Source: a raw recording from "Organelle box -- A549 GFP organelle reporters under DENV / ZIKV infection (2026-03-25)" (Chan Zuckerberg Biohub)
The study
Live A549 human lung adenocarcinoma cells, each well carrying one GFP-tagged organelle marker (NPM1, H2BC21, ACTB, SLC3A2 or G3BP1), were imaged in 3D every 6 h on a spinning-disk confocal in two uninfected wells, one Dengue-infected well and one Zika-infected well.

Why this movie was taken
It is one field of uninfected well A3, a control for the infected fields with the same marker; it was not chosen for any event. Left: GFP-tagged ACTB, a marker for the actin cytoskeleton, as the archive's maximum projection, which may not span the cells' whole depth. Right: label-free phase, one plane, reconstructed from brightfield. There are 4 frames, at 0, 6, 12 and 18 h after the first; filming began a few hours after virus was added to the infected wells. Scale 0.353 µm per pixel. GFP is shown with fixed contrast and gamma 0.7, and the brightest parts can saturate. Bleaching, drift and focus were not corrected. Cells can move, divide or detach unseen between frames. Predicted nucleus and membrane channels are not shown.

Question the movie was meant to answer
How do cell number, cell shape and the GFP-ACTB signal look over 18 h without virus, as a baseline for the infected wells?

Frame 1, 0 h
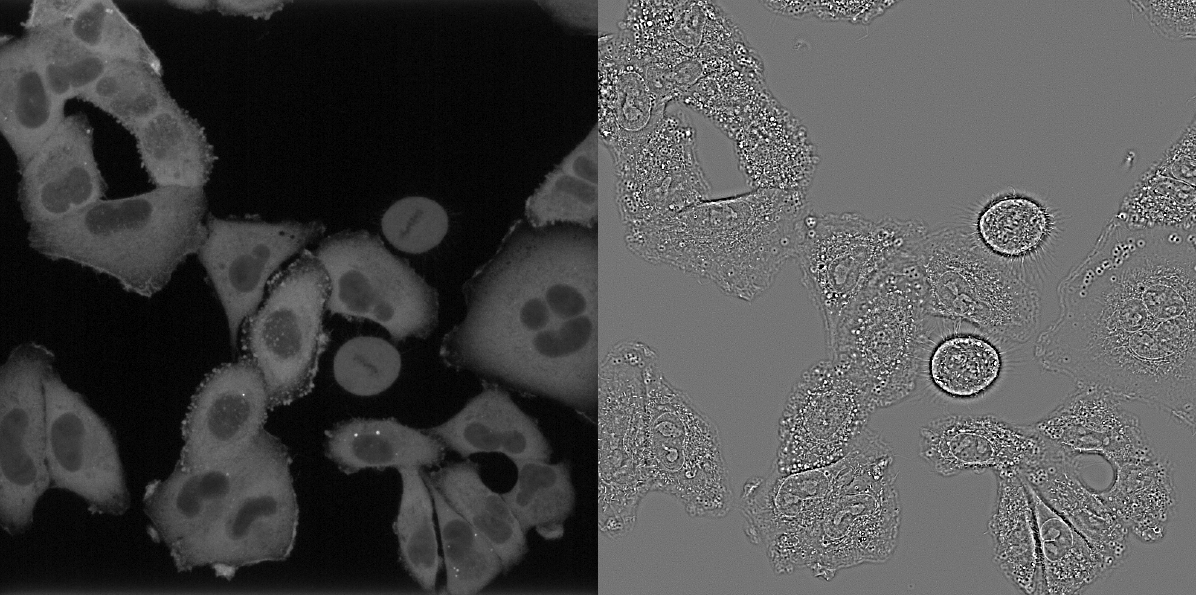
These are A549 lung adenocarcinoma cells, an epithelial line that spreads, crawls and divides on open substrate. Their β-actin cycles between soluble monomers and filaments: polymerisation at the margin pushes out ruffles and spikes, while the cortex sets cell shape and tension. GFP-ACTB reports both pools, so local brightness reflects actin concentration rather than filaments alone. The 6 h series asks how this balance, cell shape and cell number drift without virus, as the baseline for the Dengue and Zika wells.

The culture is subconfluent and proliferating. Cells sit in small, flat islands with bare substrate between them. Most GFP-ACTB is diffuse in the cytoplasm, probably largely monomer, and is lower in nuclei, consistent with the active nuclear export of actin known from other cells. Filament-rich structures probably account for the brighter dots and small ruffles studding free edges. A few cells hold bright cytoplasmic puncta of unknown identity. Two rounded cells are in metaphase: chromosomes exclude GFP as a dark central bar, and phase shows fine radiating fibres, probably retraction fibres still holding them to the substrate. Several nuclei are lobed, and one very large cell has a cluster of about four nuclei or lobes, suggesting earlier failed division or abnormal segregation.

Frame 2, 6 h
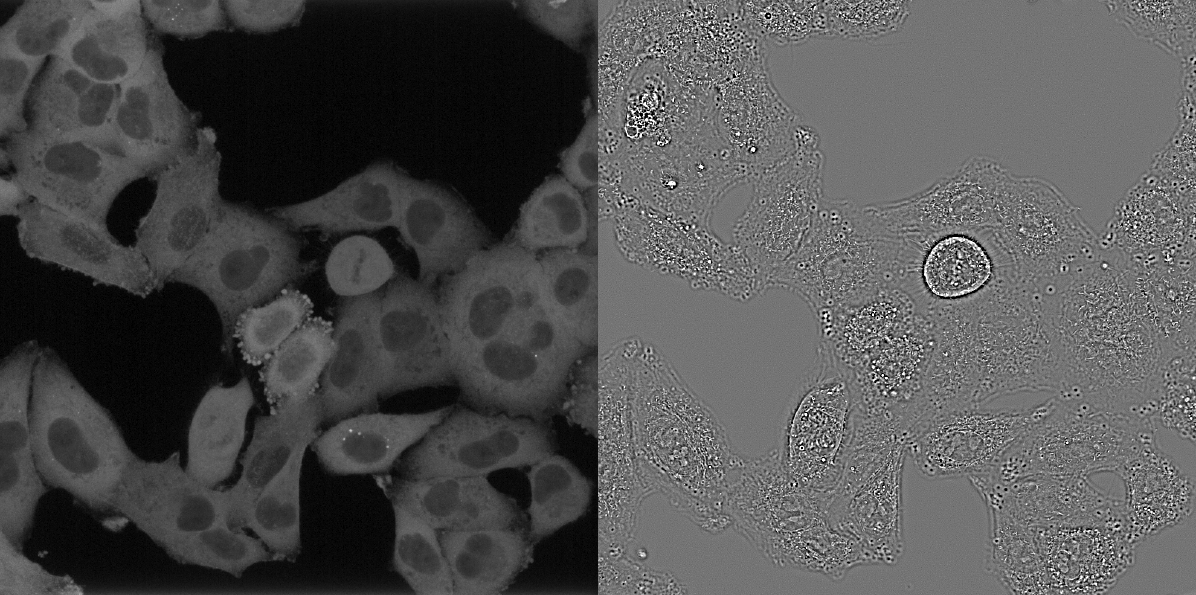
The culture has kept spreading and dividing, and the separate islands around the centre now join into one irregular sheet around open gaps. Cells in view rise from about 30 to about 40, too fast for division alone in a line that doubles in about 22 h [PMC1368995], so some have probably crawled in from outside. Both earlier metaphase cells are gone and flat interphase neighbours occupy that area; some are probably their daughters, but 6 h gaps hide lineage. A rounded cell is in metaphase now, most likely a new division. A smooth, brighter, elongated cell nearby has lost its clear nuclear shadow and holds two faint GFP-poor patches about 9 µm apart, so it is probably in mitosis, with chromosomes either gathering or already separating.

Many free edges carry fewer actin-rich dots, and diffuse GFP-ACTB is about a tenth dimmer, probably from thinner, more spread cells, though imaging could contribute. The exception is a compact, bright pair with knobbly margins, either retracting with actin-rich blebs or recently divided; the dot-edged cells seen here earlier are candidates. The large cell, apparently displaced, now shows two large and at least two small nuclei, favouring separate nuclei over lobes. One cell keeps its perinuclear puncta, suggesting persistent bodies. Phase also shows a coarse, granular clump with no GFP of its own on the upper-left cells, absent at 0 h: perhaps remains of a dead cell, or a cluster of vacuoles.

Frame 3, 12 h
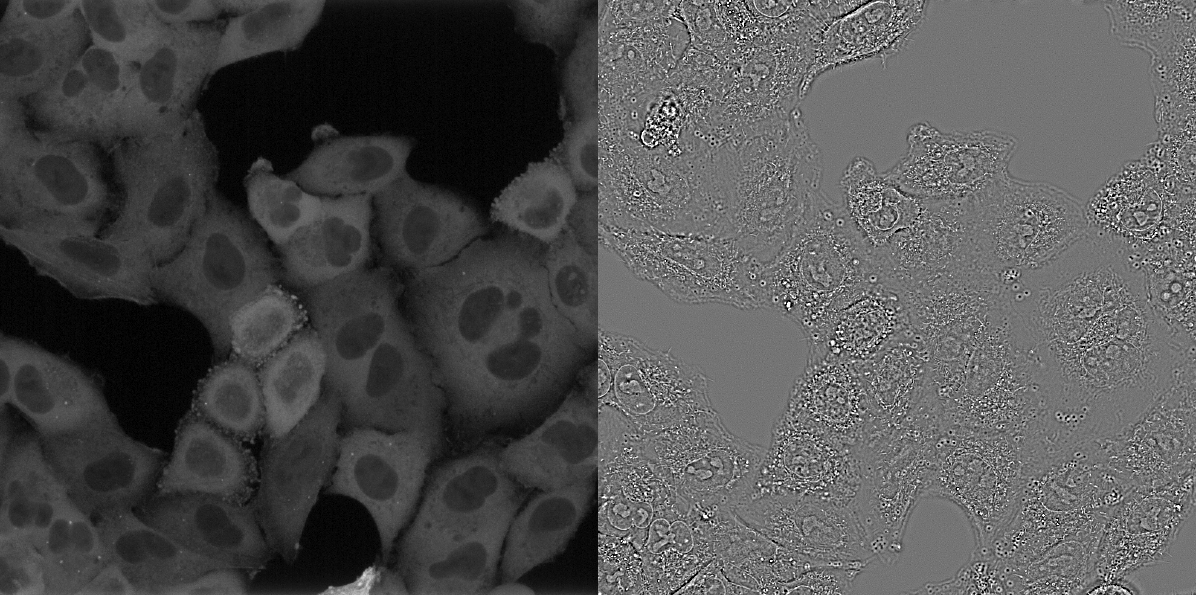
The islands are fusing into a more continuous sheet as cells spread and multiply, and cells now cover about three quarters of the field. The small gap in the upper-left group and the narrow gaps among the lower-right cells have closed, and the lower-left opening has shrunk, while the large open space at the top remains. Crawling, spreading and added cells probably all contribute.

No metaphase plate is visible now, though a smooth, rounded cell cut off by the lower border may be dividing. Where the smooth elongated cell lay, two compact cells with actin-rich beaded margins sit together, probably its daughters, which fits the suggestion that it was in mitosis. The metaphase cell's site is near a brighter pair with lobed nuclei, plausible daughters, though one resembles an earlier lobed neighbour.

The earlier knobbly pair stays compact: one cell keeps its beads, the other is smoother. Their survival argues against collapse toward death and suggests slow spreading. The multinucleate cell is broader but undivided; wider spreading need not mean growth, and 12 h is shorter than one cell cycle. Diffuse GFP-ACTB is about a quarter dimmer than at 6 h across the covered area. Another uninfected field of this well dips too, so a shared imaging change is as likely as thinner cells. The granular clump persists on the upper-left cells.

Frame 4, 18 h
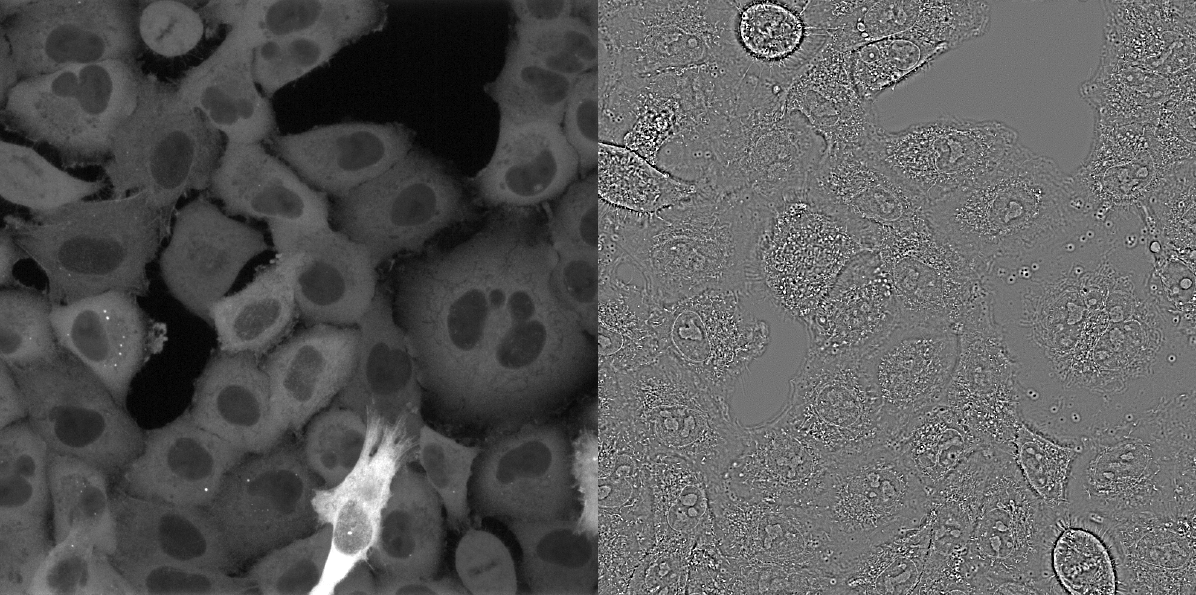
The uninfected culture keeps proliferating and filling open substrate, and cells now cover almost nine tenths of the field. About 49 are in view, the lower opening has closed and the left one is now a narrow channel, while the large upper gap has shrunk. Two rounded cells hold metaphase plates, visible as GFP-free bars. A bright cell at the left edge, smooth-bodied with a faint nuclear shadow and fine attachment fibres, may be in or entering mitosis, and a polygonal cell beside the channel has also lost its clear nuclear shadow. Narrow slits crossed by fine fibres surround the rounded and left-edge cells, as if mitotic rounding pulls cells away from neighbours and locally reopens the sheet.

Three of the four compact cells beside the channel have probably flattened, losing most edge beads and showing clearer nuclear shadows. This supports slow spreading, perhaps after division, with cortical actin redistributed and less cytoplasm over the nucleus. The fourth stays beaded. Diffuse GFP-ACTB has returned to about its 6 h level, so the earlier dimming was not mainly bleaching.

A far brighter cell lies where the lower gap closed, extending parallel actin-rich protrusions. Its nucleus is bright too, so it probably makes much more GFP-ACTB, a spread in expression the infected wells must be judged against. The multinucleate cell remains undivided.

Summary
A549 cells link growth, crawling and division through actin: polymerisation at free edges spreads the cell, and the cortex rounds it up for mitosis. GFP-ACTB reports monomer and filament together, and most of it is diffuse and lower in interphase nuclei. At 0 h, cells form flat islands with bare substrate between them, and two rounded cells are in metaphase. By 6 h, flat cells occupy that area, the islands are joining and a new metaphase cell has appeared. By 12 h, two compact, bead-edged cells lie where a smooth, elongated, probably mitotic cell had been, and are plausibly its daughters. By 18 h, most such compact cells have probably flattened, two cells are in metaphase, and the sheet is nearly continuous apart from the upper gap, a narrow channel and slits around rounded cells. Division, spreading and crawling probably all helped to close the gaps, but the 6 h intervals hide their shares. One large multinucleate cell persists throughout without dividing.

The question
The movie answers this partly. Cell number rises clearly: by eye, about 30, 41, 45 and 49 cells are wholly or partly in view at 0, 6, 12 and 18 h. The overall rise fits the 22 h doubling reported for A549 [PMC1368995], but the first step is too fast for division alone, so cells also entered the field. Cover rises from about 49 to 88% of the field, roughly in step with number, so area per cell stays near 700-800 µm² and does not fall from 6 to 18 h: cells fill gaps rather than becoming individually more cramped. Most stay flat and attached, with complete rounding mainly mitotic. No cell is seen to die, though a granular clump on the upper-left cells from 6 h might be dead-cell remains. Typical GFP-ACTB stays diffuse; its median falls by about a third by 12 h and then recovers most of that by 18 h. Bleaching alone cannot explain recovery, and another field of this well also dips at 12 h, so imaging may contribute. Infected wells should therefore be compared at matched times and densities. One field with four frames cannot give division rates or well-to-well variation.

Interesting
1. Compact cells with actin-rich beaded edges, granular phase texture and weak nuclear shadows appear as close pairs at 6 and 12 h, and most seem to flatten by 18 h. This may be a respreading state after division, most plausibly for the second pair; the first may be the two dot-edged cells of 0 h drawn together, so retraction or stress is possible. Confidence is moderate to low. Imaging every 5 min with a chromatin marker would test it.

2. The multinucleate cell keeps two large and several small nuclei from 6 to 18 h, spreading broadly without visible division. It may have arisen by failed cytokinesis, abnormal segregation or fusion. Persistence is fairly certain, cause is not, and 18 h is less than one reported doubling time, so arrest cannot be inferred. Longer lineage tracking, EdU and p21 staining would help.

3. A far brighter cell, probably the one at the lower border at 12 h, extends parallel protrusions at 18 h; another bright patch lies at the right edge. Another field of this well holds clusters of such bright cells from 0 h, so expression differences are a property of the culture. High GFP-ACTB might alter protrusion, or simply make it visible; a causal effect is uncertain. Sorting cells by GFP, then measuring total actin, phalloidin staining and motility, would separate these.

